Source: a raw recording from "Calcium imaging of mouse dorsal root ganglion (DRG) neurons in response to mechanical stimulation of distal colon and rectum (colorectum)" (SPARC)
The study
The authors image DRGs ex vivo, still connected to the distal colon and rectum, to characterise how colorectal sensory neurons respond to mechanical and chemical stimuli and where they lie in the thoracolumbar and lumbosacral ganglia.

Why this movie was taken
It is one of many recordings collected across ganglia, mice and stimuli, not chosen for what it shows. It films the T13 DRG of a female mouse (29.7 weeks, saline group). VGLUT2 sensory neurons express GCaMP6f, brighter when calcium rises. The stimulus, read from the file name, is probably graded colorectal distension (15 to 60 mmHg); onset times are not recorded. Only a small share of a ganglion's neurons serve the colon. Widefield; 175 frames, one kept in 12 of 2100, over about 35 s (estimated from this mouse's other recordings), so brief events can be missed. Scale unknown. Top: fluorescence as deposited, reduced in size. Bottom: same field, aligned, each spot's rise over baseline relative to its surroundings (black none, white 4%), lightly smoothed; it hides field-wide changes, and focus shifts, movement, debris or dust can light it up.

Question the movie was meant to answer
Do any neurons in this ganglion change their calcium signal during the recording, and if so which and when?

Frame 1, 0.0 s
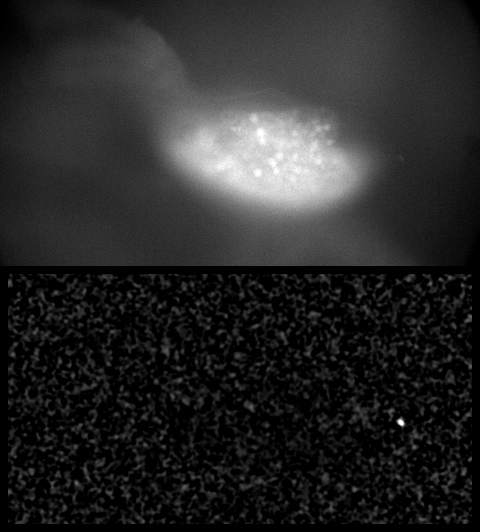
The T13 ganglion holds the cell bodies of sensory neurons whose axons run one way to the periphery, a few of them to the colorectum, and the other way into the spinal cord. When distension stretches the gut wall, mechanosensitive endings depolarise and fire. Spikes that reach the soma open voltage-gated calcium channels, and GCaMP6f brightens within a fraction of a second, then fades over roughly a second or more as calcium is cleared. The experiment asks which somata report graded pressure; in lumbosacral ganglia, low-threshold afferents answer every step from 15 mmHg, whereas high-threshold ones answer only from 30 mmHg (PMC6513768).

The resolved neurons now appear to be at rest. Dozens of round somata stand out against the diffuse glow of out-of-focus neurons, and a paler nerve or root leaves one end. Steady brightness alone does not mean activity, since it also depends on GCaMP6f expression, resting calcium and depth. No bright soma rises clearly above its baseline; a faint soma-sized rise beside the brightest pair hardly clears the flicker. The one strong signal coincides with a faint speck beyond the ganglion's opposite end, where no cell bodies are visible, so it is probably loose material, such as debris or a stray strand, rather than a neuron. Many deeper neurons are blurred, so silent and unseen cells cannot be fully separated.

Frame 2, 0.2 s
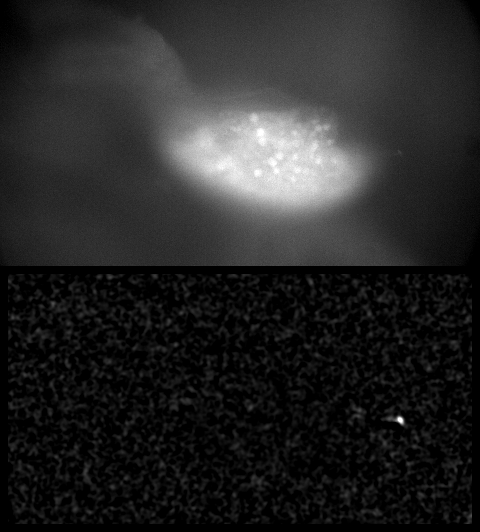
The ganglion's resolved neurons stay quiet over this fifth of a second, keeping their resting brightness. GCaMP6f reports a strong burst of spikes within about this time, so no bright visible neuron seems to have begun a vigorous response. Beside the brightest pair of somata a faint soma-sized glow, well under 2% above its surroundings, persists just at the edge of the flicker; it could be a dim cell with slightly raised calcium, or noise. A single spike, or firing in a deep, blurred cell, could also go unnoticed. Without a recorded onset time, this near-silence cannot tell us whether the colon has been distended yet.

The only clear signal is still the speck outside the ganglion. It has shifted slightly and now has a faint tail pointing toward the ganglion. A calcium rise would brighten a soma in place, so this displacement strengthens the reading of loose material, perhaps a strand of tissue swaying in the bath. The tail is probably the same object moving or turning, not calcium spreading along an axon.

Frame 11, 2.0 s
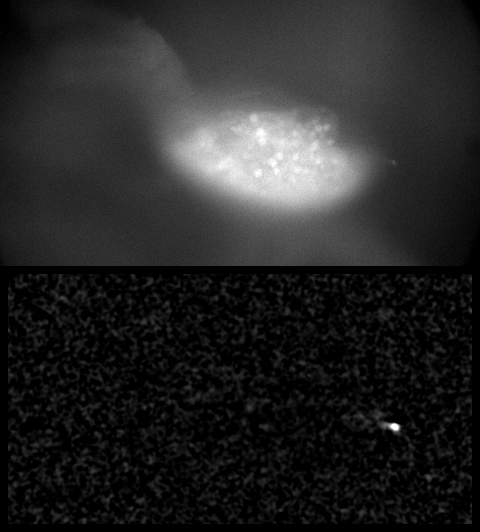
One dim neuron beside the brightest pair of somata may already be slightly active: a compact, roughly soma-sized spot stays about 0.9% above its later level relative to its surroundings through these two seconds, weak but in one place. It matches no bright cell body, so it could be a small or deeper cell, and raised calcium is a better explanation than tissue movement, since the bright cells next to it do not change. The other neurons remain quiet; no resolved soma brightens and fades as a GCaMP6f transient would. Because the spot was up from the start, the recording shows no onset and cannot tie it to distension.

The speck beyond the ganglion's end swings back and forth, sideways and inward by 1.2 s, outward again by 1.6 s, then inward once more. A faint thread joins it to the ganglion, which favours a tethered strand, probably loose connective tissue or a torn fibre swaying in the bath, over free-drifting debris.

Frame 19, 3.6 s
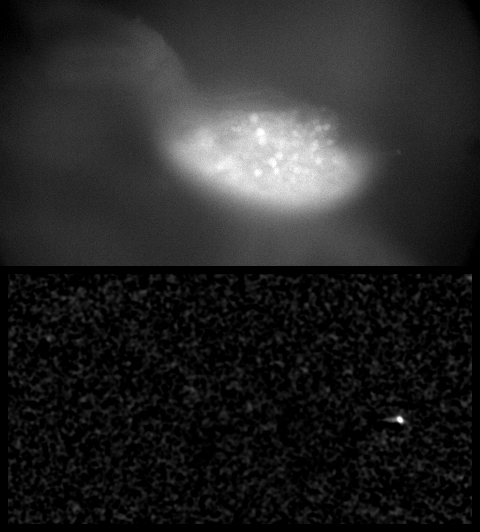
The dim neuron beside the brightest somata keeps its slight rise: its signal persists, may dip near 3 s, and is climbing again by 3.6 s. The rise is only about one percent of the local glow, as expected if a small or blurred cell is diluted by out-of-focus light. The resolved bright neurons stay quiet, with no rise and decay of a GCaMP6f transient, so there is no sign that distension has recruited any of them. A second, weaker smudge beside another cluster of bright cells, strongest near 2.4 s, is elongated and hugs a cell's edge, so a small tissue shift could explain it.

The strand outside the ganglion keeps flicking. It jumps outward and dims at 2.4 s, is back inward by 2.6 s, stays near there until 3.2 s, then swings outward within 0.2 s and dims again. Each jump is over by the next frame we have, so the true motion may be faster than it looks here. Bath flow could drive it; calcium signalling would not displace it.

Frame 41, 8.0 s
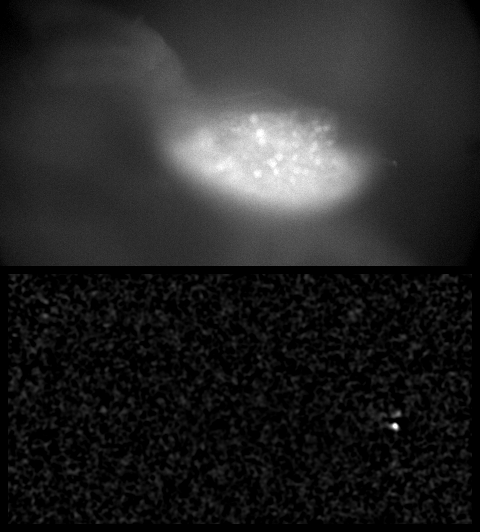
A dim neuron beside the brightest somata probably raises its calcium: a compact spot, nearly as wide as a resolved soma, strengthens from about 3.6 s, peaks near 1.2% above its local baseline between 4.0 and 5.2 s, and falls back within about 0.6 s, by 5.8 s. That plateau and quick fall suit a short train of spikes ending. Movement explains it poorly, since the bright cells beside it stay flat and the spot has no dark partner. The same position also brightens transiently in another recording of this ganglion, which supports a real cell. Whether distension drove it is unknown, because the onset is not recorded. The resolved bright neurons stay quiet throughout, which fits a T13 ganglion with few colonic afferents in focus, or a colon not yet distended.

The strand outside the ganglion swings repeatedly around one place with no net drift, supporting a tether, while the ganglion itself hardly moves. That makes bath flow a likelier driver than tugging by the gut. The strand's apparent splitting is not physical; the change map blends neighbouring moments, so one tip appears at two positions.

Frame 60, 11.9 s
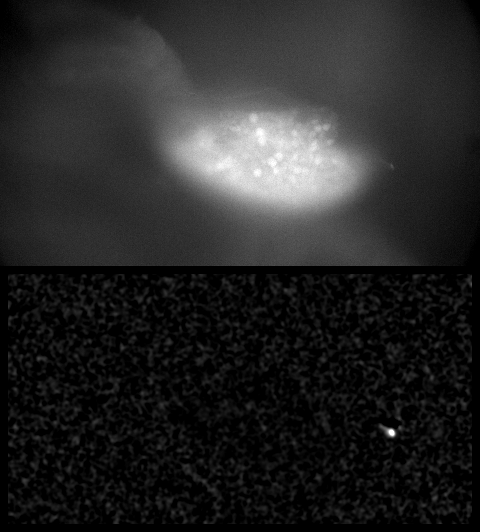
The ganglion's neurons show no new calcium response: over nearly four seconds no focused soma brightens and decays, and the dim cell beside the brightest somata stays near its baseline after its earlier rise. If that cell was reporting a stimulus, its drive has stopped or become too weak to see. At 11.9 s a very faint line runs along one margin of the ganglion. It follows the tissue edge rather than any cell body and barely exceeds the flicker, so a slight shift of the ganglion is likelier than activity in a fibre. Almost twelve seconds without a strong transient argues against strong, sustained firing in the bright visible cells, but brief or weak responses and activity in blurred cells remain possible, and the distension may not have begun.

The strand outside the ganglion keeps swinging. It dims around 9.3 to 9.7 s as its tip reaches outward on either side of a brief return, swings far inward by 10.3 s, and by 11.9 s has swung sideways and inward again. The thread now extends clearly back toward the ganglion, strengthening the reading of a strand anchored there and moved by bath flow or tissue motion.

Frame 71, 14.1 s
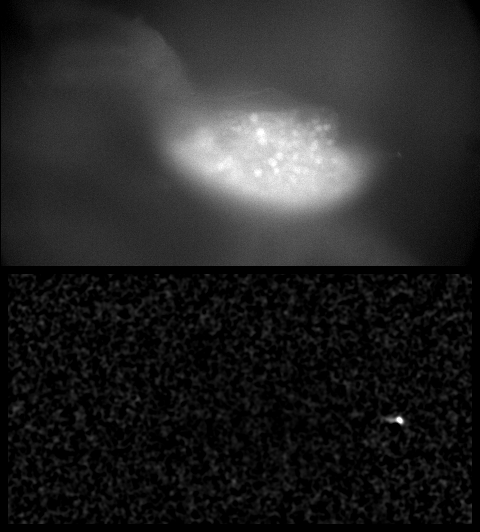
The ganglion's neurons stay quiet for another two seconds. No focused soma brightens and decays, and the dim cell beside the brightest somata does not rise again. The faint line seen along the ganglion's margin at 11.9 s is gone within 0.4 s and does not return, so it was flicker or a momentary tissue shift rather than a fibre carrying a response. Fourteen seconds without a strong transient still leaves open whether the colon has been distended, or whether its afferents simply lie outside the cells in focus.

The strand beyond the ganglion reaches its other side by 12.3 s, where it dims, comes partly back by 13.1 s, then lies out again by 13.9 to 14.1 s. Its tail changes angle as the tip moves but keeps pointing toward the ganglion, which suggests a pivot there. The tip is often somewhere new in each successive view, a fifth of a second apart, so its true rhythm is unresolved and cannot separate bath flow from tugging by the attached gut.

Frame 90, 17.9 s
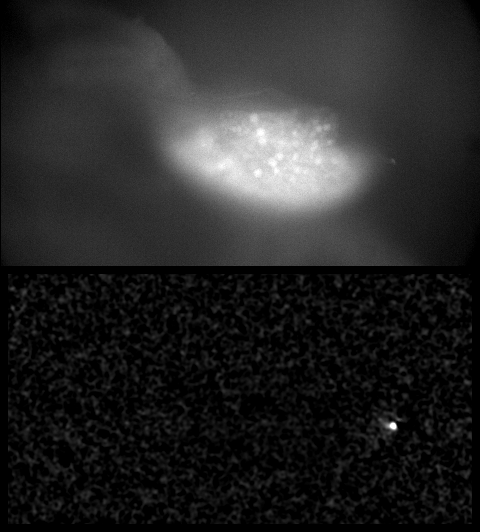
The ganglion's neurons remain quiet for another 3.8 s, about halfway through the recording. No focused soma brightens and decays, and neither the dim cell by the brightest somata nor the line along the margin returns. The change map would hide a rise shared by the whole ganglion, but the fluorescence itself only drifts down by under 1%, as slow bleaching would do, so there is no sign of broad recruitment. If distension has begun, it is not strongly driving any resolved cell; weak or brief firing could still be missed.

The strand beyond the ganglion's end stays on one side until about 15.5 s, then swings to and fro: it is far over on the other side at 16.3 s, back by 16.7 s, over again by 16.9 s, back at 17.7 s, and closer to the ganglion at 17.9 s. These are repeated rapid crossings without a steady rhythm, which fits uneven bath flow somewhat better than regular tugging, though irregular gut movement remains possible.

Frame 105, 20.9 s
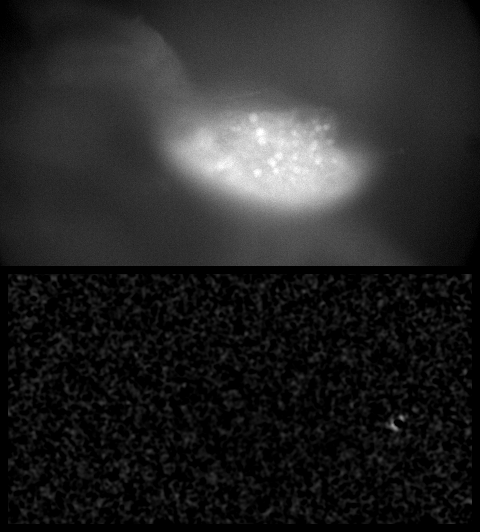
The ganglion's neurons stay quiet for another three seconds. No focused soma brightens and decays, and the brightest cell bodies keep their resting level, so there is still no sign that distension has recruited a resolved neuron. By about 21 s, any sustained strong drive to these cells would probably have shown. Either the stimulus has not come or the colonic afferents here are few, weakly driven or out of focus.

The strand beyond the ganglion's end swings outward by about 18.9 s, returns toward the ganglion by 19.9 s, then moves out again. By 20.9 s it has faded in the fluorescence itself, leaving a weak broken ring around a dark centre in the change map. The dark centre is a place where the strand's light has fallen below baseline, not a silenced cell. The strand has probably tilted out of focus as well as sideways, so its motion seems to include depth, though motion blur could also contribute.

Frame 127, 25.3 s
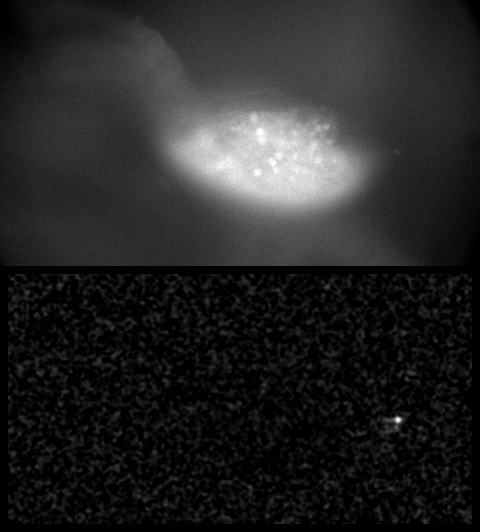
The ganglion's neurons stay quiet for another 4.4 s, now about 25 s in. The brightest cell bodies hold their resting fluorescence, and no focused soma rises and decays. One very faint smudge lies near them at 24.5 s but is gone by 25.3 s. It barely exceeds the flicker, has no visible build-up or decay, and does not lie on the dim cell that rose early in the recording, so noise or a small tissue shift explains it at least as well as calcium entry. If pressure has been rising, it has not yet driven any resolved neuron strongly; without an onset time, an unstimulated colon fits equally well.

The strand beyond the ganglion's end is bright again within 0.2 s, by 21.1 s, so its fading was a brief tilt out of focus or motion blur, not detachment or bleaching. It swings far inward at 21.3 s, lies outward in each view from about 22.3 to 23.3 s, moves in toward the ganglion by 24.1 to 24.5 s, then out again. It is brighter when inward and dimmer when stretched outward, which supports an arc that includes depth.

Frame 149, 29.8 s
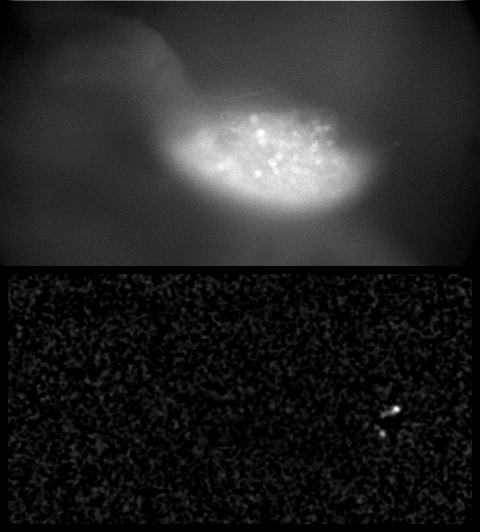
The ganglion's neurons stay quiet through another 4.5 s, to almost 30 s. The resolved cell bodies keep their resting GCaMP6f level, none rises and decays, and neither the faint smudge near the brightest somata nor the dim cell beside them brightens again. With about 5 s left, there is still no sign that distension has recruited a focused neuron, although weak firing, blurred cells or a colon not yet distended remain possible.

The strand beyond the ganglion's end makes one of its widest swings, sweeping from outward and dim at 28.0 s to far inward at 28.2 s, where it lies bent against the ganglion's edge. It holds on that side until 29.0 s and flips to the opposite side by 29.8 s. There its thread is resolved in the fluorescence, angled from the ganglion to the tip, which supports a flexible tether. The dark gap is probably where it usually lies. The dimmer spot across that gap matches nothing in the fluorescence at this instant; it is the same tip at a neighbouring moment, blended in by smoothing over time, not a second active structure.

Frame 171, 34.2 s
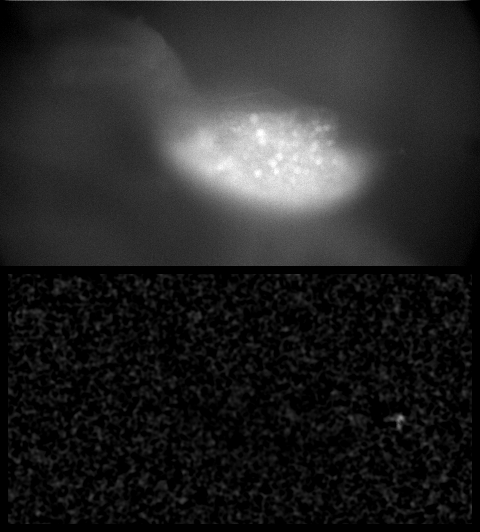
The ganglion's neurons reach almost the end of the recording without a convincing late calcium response: over these 4.4 s no focused soma rises and decays. Very faint smudges over the ganglion and its nearer end at 34.2 s barely exceed the flicker. One lies where a neuron responded in two other recordings of this ganglion, but at about 0.5% it is too weak to separate from noise, so late recruitment is neither shown nor ruled out.

Across about 34 s, then, the only probable response is the early, weak rise of one dim cell beside the brightest somata. The silence of the resolved neurons does not show they are insensitive to distension: the stimulus may fall outside the recording, few T13 neurons serve the colon, and glow from out-of-focus neurons dilutes any one soma's rise. Steady firing throughout could also be absorbed into its baseline.

The strand beyond the ganglion's end swings back inward by 30.0 s, outward and dim by 31.0 s, and sways between until a wide inward swing at 33.2 s, then shifts outward and dims by 34.2 s, probably tilting out of focus as at 20.9 s. This is movement, probably passive, rather than neuronal signalling.

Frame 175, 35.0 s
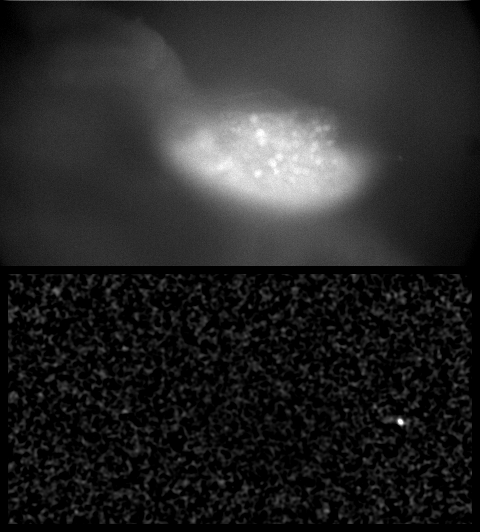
The ganglion's neurons stay quiet to the last frame: no focused soma brightens in these final 0.8 s, and the resolved cell bodies keep their resting GCaMP6f level. The faint smudge at the ganglion's nearer end persists weakly at 34.4 s and is lost by 34.6 s, with no cell outline, so it gives no support for late recruitment. The coarser flicker at 35.0 s covers empty bath and ganglion alike, because the last frame has fewer neighbours to be smoothed with, and is not low-level firing.

The strand beyond the ganglion's end swings sideways by 34.4 s, then settles into one compact bright spot by 35.0 s, with a faint tail still pointing toward the ganglion. Its recovery again fits a brief tilt or motion blur, although reduced smoothing may exaggerate the final brightness. The movie therefore ends with passive movement and no neuronal response beyond the weak early rise in one dim cell, which leaves the other cells' sensitivity to distension untested rather than disproved.

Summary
The T13 ganglion houses sensory cell bodies that link peripheral tissues, including a little of the colorectum, to the spinal cord. When gut-wall stretch makes an ending fire, spikes reaching the soma let calcium in, and GCaMP6f brightens and then fades over roughly a second.

One dim neuron probably did this weakly. Beside the brightest pair of somata, a compact, nearly soma-sized spot was about 0.9% above its later level from the start, strengthened to about 1.2% above its local baseline at 4.0 to 5.2 s, and fell back by 5.8 s. From 0 to 35.0 s, dozens of resolved somata kept their resting fluorescence. A line along the margin (11.9 s) and smudges at 24.5 and 34.2 to 34.4 s barely exceeded flicker, so slight tissue shifts or noise probably explain them.

The strongest change lay beyond the ganglion's end, where a thin strand swung irregularly, sometimes by three soma widths within 0.2 s. It brightened as it came inward and dimmed as it reached outward (as at 20.9 and 34.2 s), probably tilting out of focus. Its tail kept pointing toward the ganglion, so it is probably tethered and moved passively.

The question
Probably one neuron changed its calcium signal: the dim cell beside the brightest somata, raised from 0 s, highest at 4.0 to 5.2 s and back by 5.8 s. Two things support a real cell: its bright neighbours stay flat, and the same position brightens transiently at about 11 s in another recording of this ganglion. Its link to distension is unknown. No brightly resolved neuron detectably responded, and a strong transient lasting a second or more is unlikely to have been missed, since two other recordings of this ganglion show local rises of about 3% and 6% in single somata by the same measure. The movie cannot exclude single spikes, activity in deep, blurred cells or steady firing absorbed into the baseline. The ganglion's overall fluorescence only drifted down by about 1%, so there is no sign of a shared rise. Without a recorded stimulus onset, it cannot show that the silent neurons are insensitive to distension. Stretch-sensitive muscular endings are also rare in the splanchnic supply from thoracolumbar ganglia, about 10% of mechanosensitive afferents (PMC6288476).

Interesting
1. The dim cell was already raised when recording began and fell quickly near 5.5 s. It could be a colonic afferent caught late in a response, a spontaneously firing cell, or one disturbed by the start of imaging. I am fairly confident it is a cell, unsure why it fired. Full-rate imaging focused on it, with pressure logged and repeated, would separate these.

2. The strand beyond the ganglion fluoresces and seems anchored. It could be a torn GCaMP-filled axon or autofluorescent connective tissue. The ganglion hardly moves while it swings, which favours bath flow over tugging by the gut. Axon and collagen staining would identify it; stopping the bath flow would test the driver.

3. Some somata stay much brighter than their neighbours throughout. They could express more GCaMP6f, hold more resting calcium, fire steadily or simply lie nearer focus. The difference is clear, its cause unknown. A calcium-independent reference signal with optical sectioning would separate expression and depth from calcium; blocking sodium channels would test for steady firing.

